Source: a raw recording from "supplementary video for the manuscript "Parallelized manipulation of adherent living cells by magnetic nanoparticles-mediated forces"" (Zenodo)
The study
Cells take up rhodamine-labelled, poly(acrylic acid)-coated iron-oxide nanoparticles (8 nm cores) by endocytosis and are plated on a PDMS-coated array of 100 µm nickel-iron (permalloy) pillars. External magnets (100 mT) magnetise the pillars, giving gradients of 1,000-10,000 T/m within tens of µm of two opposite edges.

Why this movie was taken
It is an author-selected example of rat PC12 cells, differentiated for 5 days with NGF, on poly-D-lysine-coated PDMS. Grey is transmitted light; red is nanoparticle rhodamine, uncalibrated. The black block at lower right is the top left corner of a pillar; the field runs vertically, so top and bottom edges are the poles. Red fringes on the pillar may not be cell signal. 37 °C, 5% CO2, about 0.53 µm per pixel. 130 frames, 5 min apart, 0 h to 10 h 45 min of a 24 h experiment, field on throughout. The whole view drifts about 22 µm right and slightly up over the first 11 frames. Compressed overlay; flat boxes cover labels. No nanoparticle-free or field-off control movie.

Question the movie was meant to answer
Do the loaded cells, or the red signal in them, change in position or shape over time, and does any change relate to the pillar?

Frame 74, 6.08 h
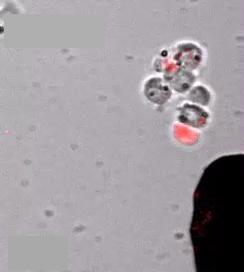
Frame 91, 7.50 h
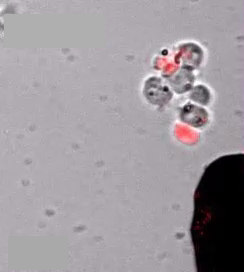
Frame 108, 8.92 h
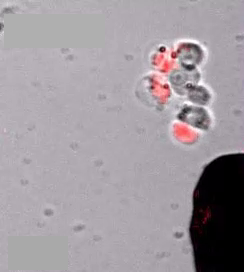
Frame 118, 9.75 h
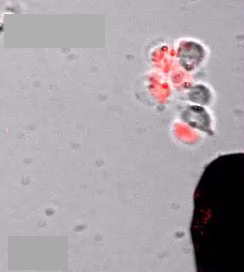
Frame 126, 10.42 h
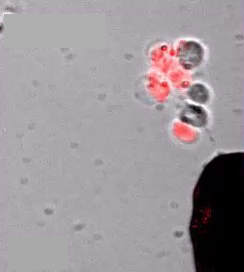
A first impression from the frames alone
Rhodamine rises in each cell with or after structural failure, reversing hours of fading. Seen: these cells become dim or nearly unlabelled by about 4-7 h. The upper-left cell then brightens as it collapses near 6 h, the lower-left from about 8 h after swelling, and the middle from about 9.3 h after flattening. Nearby refractile cells remain dim. The repeated order within one field argues against a global lamp or threshold change. Known: crowding and iron oxide can quench attached dyes, endosomal rupture can change brightness, and dying cells can be autofluorescent. Inference: fluorescence may report endosomal state or death rather than particle dose, so earlier loss may partly be quenching during lysosomal packing as well as bleaching. This affects any use of rhodamine as a position marker. Label moving between touching dead cells and focus shifts remain alternatives.

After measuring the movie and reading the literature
Red label returns as cells collapse
In one cluster of seven nanoparticle-loaded PC12 cells, three became strongly and diffusely red around the time they visibly broke down, two of them after fading almost to nothing, while three intact neighbours stayed dim; what the red light is remains untested.

The tests that would identify the red light cannot be run here: no viability dye, spectrum, lifetime, iron measurement or particle-free dying cell exists. The mechanism is therefore untested, and death is inferred from shape.

What is seen is narrower than first claimed. Of seven tracked cells in one cluster, three lose their structure and all three become strongly red. Three intact neighbours do not rise lastingly, and one cell is bright throughout. Only the lower-left and middle cells had faded to near the floor (2.6 and 2.0 before rising to 116 and 111). Their lasting structural steps, at frames 95 and 110, precede red onset at 97 and 112 by about 10 min. The upper-left cell kept visible label (26 or more), and its structural step coincides with the rise instead of leading it.

The compressed overlay could have misled in several ways. A display step is excluded at these onsets by flat pillar red, background and right-hand field. A field-wide focus or drift jump is not found. Clipping is slight at onset but reaches 37-62% later, so final levels and curve shapes are unreliable; the floor may hide dim label. The single image plane leaves local focus untested. Circles were placed by final position, which caused the upper-left error.

Several results go against a clean story. The right cell shows a structural step, and the lower cell the largest raw movement, without reddening. The failing cells touch, and red in both earlier cells jumps as the middle one collapses at about frame 109. They are not three independent events, and neither of two other movies supplies a clear lysis event. Static pillar red halves over frames 13-50, so bleaching or focus explains some of the fading.

Release and dequenching of rhodamine-bearing material is my leading explanation, at about 40%. It fits diffuse, near-simultaneous filling of the middle cell and published brightening of dyes released from iron oxide (PMC6412445). Death-linked autofluorescence (25%), binding of dye from neighbours or medium (22%) and local geometry (11%) remain. Unclipped donor pixels rise instead of falling, which weakens but does not exclude transfer.

The source does not describe this in the text read. It uses fluorescence as particle amount in two other cell lines and mentions a fast decrease in PC12 loading, whose basis is not stated. That fluorescence can depart from iron dose is already known (PMC7153379). What is left as new is a cell-by-cell timing in one cluster: worth a particle-free control, not yet a conclusion.

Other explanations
1. Death-related autofluorescence in the red channel, about 25%. For: diffuse, includes the nucleus-like remnant, death-linked. No measurement against it; a particle-free dying cell is needed.
2. Permeable dead cells binding dye or particles from neighbours or medium, about 22%. For: the three cells touch, fail in sequence, and red in all of them changes together near frame 109. Against: unclipped pixels of the possible donors rise instead of falling (upper-left 14 to 33 over frames 92-104), the middle cell fills without a front, medium red stays at floor, cells had been washed. A display floor could hide dilute dye.
3. Geometry: contents moving laterally or into focus as a cell collapses, about 11%. For: the frame-109 jump in neighbouring cells; a single widefield plane. Against: no field-wide focus change, and both a swelling and a shrinking cell brighten.
4. Lamp, threshold or display change, about 2%. Against: three separate onsets with flat controls. Such a jump does exist in S10.
The bottom cell, bright from the start (132-136), may already be dead, which does not discriminate among rivals 1, 2 and the preferred view.

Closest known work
Nearest: PMC6412445 (opened at passages): dyes on iron-oxide particles are quenched and brighten when enzymes release them. Same possible mechanism; differs in being cell-free, with other coatings, and without cell death.
PMC7153379 (opened at passages): dye on iron-oxide particles first dequenches in lysosome-like conditions and later fades in mice, so fluorescence does not simply follow iron. Differs in dye, scale (animals, days to months) and lack of single-cell death.
PMC7555211 (source; opened at passages): same particles and cells; fluorescence read as loading; recovery not described.
PMC10459729 (opened at passages): acridine orange becomes diffuse green after lysosomal leakage; differs in being a pH-trapped small dye.
PMC8693661 (search abstract only): fluorophore quenched on manganese-doped iron oxide recovers when cut free.
Left as new: only the cell-by-cell timing of a red rise with breakdown in three touching PC12 cells, cause unknown. Ten searches found no direct match.

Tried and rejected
Upper-left cell as a near-unlabelled cell that recovers: rejected. Structure-first order in all three: narrowed to two. Raw grey change as a death marker: rejected, since the lower cell scores highest without dying; the lasting-step score is better but also flags the right cell. Field-wide focus or drift at the onsets: not found. Global gain change: rejected. Simple transfer with loss from a donor: not seen in unclipped pixels, which rise. Nuclear enrichment: rejected as clipping. S10 late brightening as a replicate: rejected. Full return to frame-1 brightness: rejected. Per-cell values before frame 11: registration failed.

